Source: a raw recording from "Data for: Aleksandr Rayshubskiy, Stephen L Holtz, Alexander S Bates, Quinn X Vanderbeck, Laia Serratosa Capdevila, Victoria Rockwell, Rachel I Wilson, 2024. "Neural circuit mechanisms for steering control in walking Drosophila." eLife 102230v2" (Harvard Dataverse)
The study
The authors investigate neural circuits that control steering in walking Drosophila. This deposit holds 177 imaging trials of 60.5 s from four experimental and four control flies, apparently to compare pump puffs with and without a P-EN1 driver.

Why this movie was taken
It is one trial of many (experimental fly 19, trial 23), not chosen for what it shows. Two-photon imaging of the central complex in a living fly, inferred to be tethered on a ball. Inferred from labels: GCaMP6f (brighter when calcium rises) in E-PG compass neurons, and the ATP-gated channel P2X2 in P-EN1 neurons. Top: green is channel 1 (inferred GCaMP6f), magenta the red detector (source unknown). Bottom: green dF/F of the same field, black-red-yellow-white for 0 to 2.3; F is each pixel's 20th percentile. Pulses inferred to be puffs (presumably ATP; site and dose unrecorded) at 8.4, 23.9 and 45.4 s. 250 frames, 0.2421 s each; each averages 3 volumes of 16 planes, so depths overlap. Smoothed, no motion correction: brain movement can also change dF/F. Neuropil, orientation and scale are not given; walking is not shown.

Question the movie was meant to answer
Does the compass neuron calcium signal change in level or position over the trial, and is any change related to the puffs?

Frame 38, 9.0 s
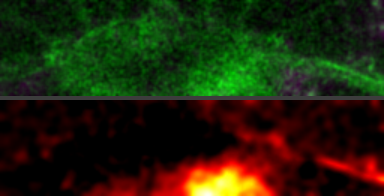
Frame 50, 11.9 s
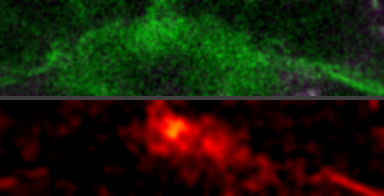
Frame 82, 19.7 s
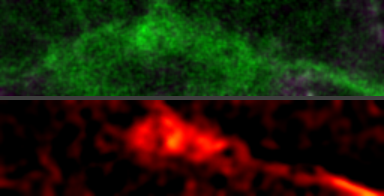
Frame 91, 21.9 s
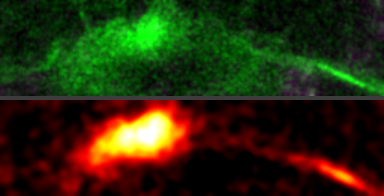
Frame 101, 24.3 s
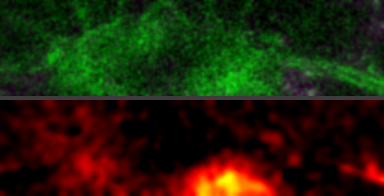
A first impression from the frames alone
E-PG activity jumps to the same low site after all three puffs while cells between stay silent. Strong activity appears low on one flank at 8.7, 24.3 and 45.9 s, within about 0.6 s of each inferred puff, from a fading, a high and a low bump on the other flank. The old bump is still visible beside the new one at 24.1-24.3 and 45.7-45.9 s, and the top does not light up on the way. Inference: a fixed group of E-PG cells gets strong local drive, probably from P2X2-driven P-EN1 cells, and wins by ring inhibition rather than pushing the bump along. Passage through the cropped lower ring, or a startle turn, remains possible.

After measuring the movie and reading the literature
Puffs send the fly's compass to one place
Three of three puffs, presumably of ATP onto cells that feed the fly's compass, were followed by compass activity fading on one side of its ring and growing at the same visible spot on the other, an effect the source paper already reports; whether the activity jumped or swept there through the hidden part of the ring is not settled.

A fly's sense of heading is carried by a bump of activity in E-PG neurons around the ellipsoid body. P-EN1 neurons normally push this bump when the fly turns. Here, by label, they are made sensitive to ATP and puffed.

First, what could not be shown. The claim that the bump is replaced without travelling needs the whole ring, and fly 19's lower ring lies outside the field. The test I could run went partly against it: at puffs 2 and 3 the visible start of the lower route holds more signal than a mix of old and new patterns, and over three flies only 2 of 7 testable puffs are free of such excess. A sweep below in 0.2 s or less would be close to noise.

What is seen is clear. After 3 of 3 puffs the old activity on the left flank fades within about half a second and strong activity grows low on the right, in the same visible bin. Only 0.9% of shifted puff times do as well. The top stays near or below baseline, which excludes a slow trip that way. The response is large, though the movie's first frame has comparable activity on the other flank.

The fixed destination repeats: 10 of 10 puffs in three experimental flies, each fly with its own place. Flies 17 and 22 reach that place from different starting positions, so a startle turn of fixed size fits poorly. Walking was not available to settle this. Control support is thin: one usable driver-free fly, with a mean rise of 0.27, and one of its six puffs coincided with a relocation.

Could processing create it? Averaging three volumes and slow calcium decay could make the brief overlap of old and new bumps, and two-bump fits win in ordinary frames too. Depth averaging and cropping hide part of the path. None of these would create a puff-locked rise at one place. Lateral motion during the transitions is about a pixel or less; motion in depth is untested.

The source paper explains the core result. It reports that P-EN1 stimulation makes the bump jump, rarely without the driver, and that it tended to jump to the same location in every trial; puffs were timed for large jumps. That timing probably explains why the bump was on the far side before these puffs. I found no analysis there of the path. Ring inhibition remains inference. The finding is genuine but already reported; only the route is open, and this movie cannot decide it.

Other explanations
1. Sweep through the cropped lower ring (about 45% for fly 19). For: excess signal on the visible start of that route at puffs 2 and 3 (z up to 5.2 and 3.8), and the old bump's centroid shifts downward as it fades (138 to 183-185; 151 to 189). Simulated travel in 0.2 s or less raises 202 deg by only 0.01-0.13 for decay constants of 0.15-0.6 s, near noise (0.09), so it cannot be excluded. Against: the visible new patch grows with constant proportions, and uneven fading of the old bump would look the same. About 10% is left for mixtures of 1 and replacement, and for the route below.

2. Travel over the top (about 3%). A 0.4 s trip predicts a rise of 0.24-0.46 at 67 deg; observed -0.15 to +0.10. A trip of 0.1 s would be missed.

3. Startle turn (about 3%). Against: common end point from different starts in flies 17 and 22. Walking data, the direct test, cannot be examined here.

4. Spontaneous bump movement (under 2%). Against: shift test, a check.

5. Brain motion or focus change (under 2%). Against: lateral shift about 1 px or less during transitions. Depth shift is untested, because planes are averaged.

6. Overlap of old and new bumps made by indicator decay and frame averaging (about 60% for the overlap alone). For: one to two frames only.

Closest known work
Nearest, opened: PMC12279373 (the source, published 2025). Same: preparation, jump, common destination, driver-free control. Left as new: only the path of the jump, which these data do not settle. PMC5440168 (opened in passages; Turner-Evans 2017): measures E-PG responses to P-EN activation in functional-connectivity experiments; no puff-driven relocation in the passages read. PMC10881393 (opened in passages): its jumps are visual bar jumps. PMC5306390 and PMC5529380 (not opened, abstracts only): ring-attractor models of this circuit. From memory, not opened: Green 2017, Green 2019 (cited by the source) and Kim 2017 (local optogenetic drive making the bump jump). These are leads, not tests.

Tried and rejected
One-bump versus two-template fits: mixed; one bump fits better in frames 35, 99, 100, 188 and 189, two templates in 101 and 190, partly because the old bump is drifting. Free two-bump fits: also win in ordinary frames, so not decisive. Route-excess test: went against clean replacement in 5 of 7 testable puffs. Travel simulation: excludes slow travel over the top, not fast travel below. fly19_trial11 as no-puff control: its frames are stripes without a ring image. Earlier wording that the puff peak exceeds all left-flank bumps: withdrawn (frame 1 reaches 2.52). Guessed PMC ids for the Green papers were wrong or unavailable. Not possible here: ball tracking, whole ring in fly 19, single planes, all 177 trials.

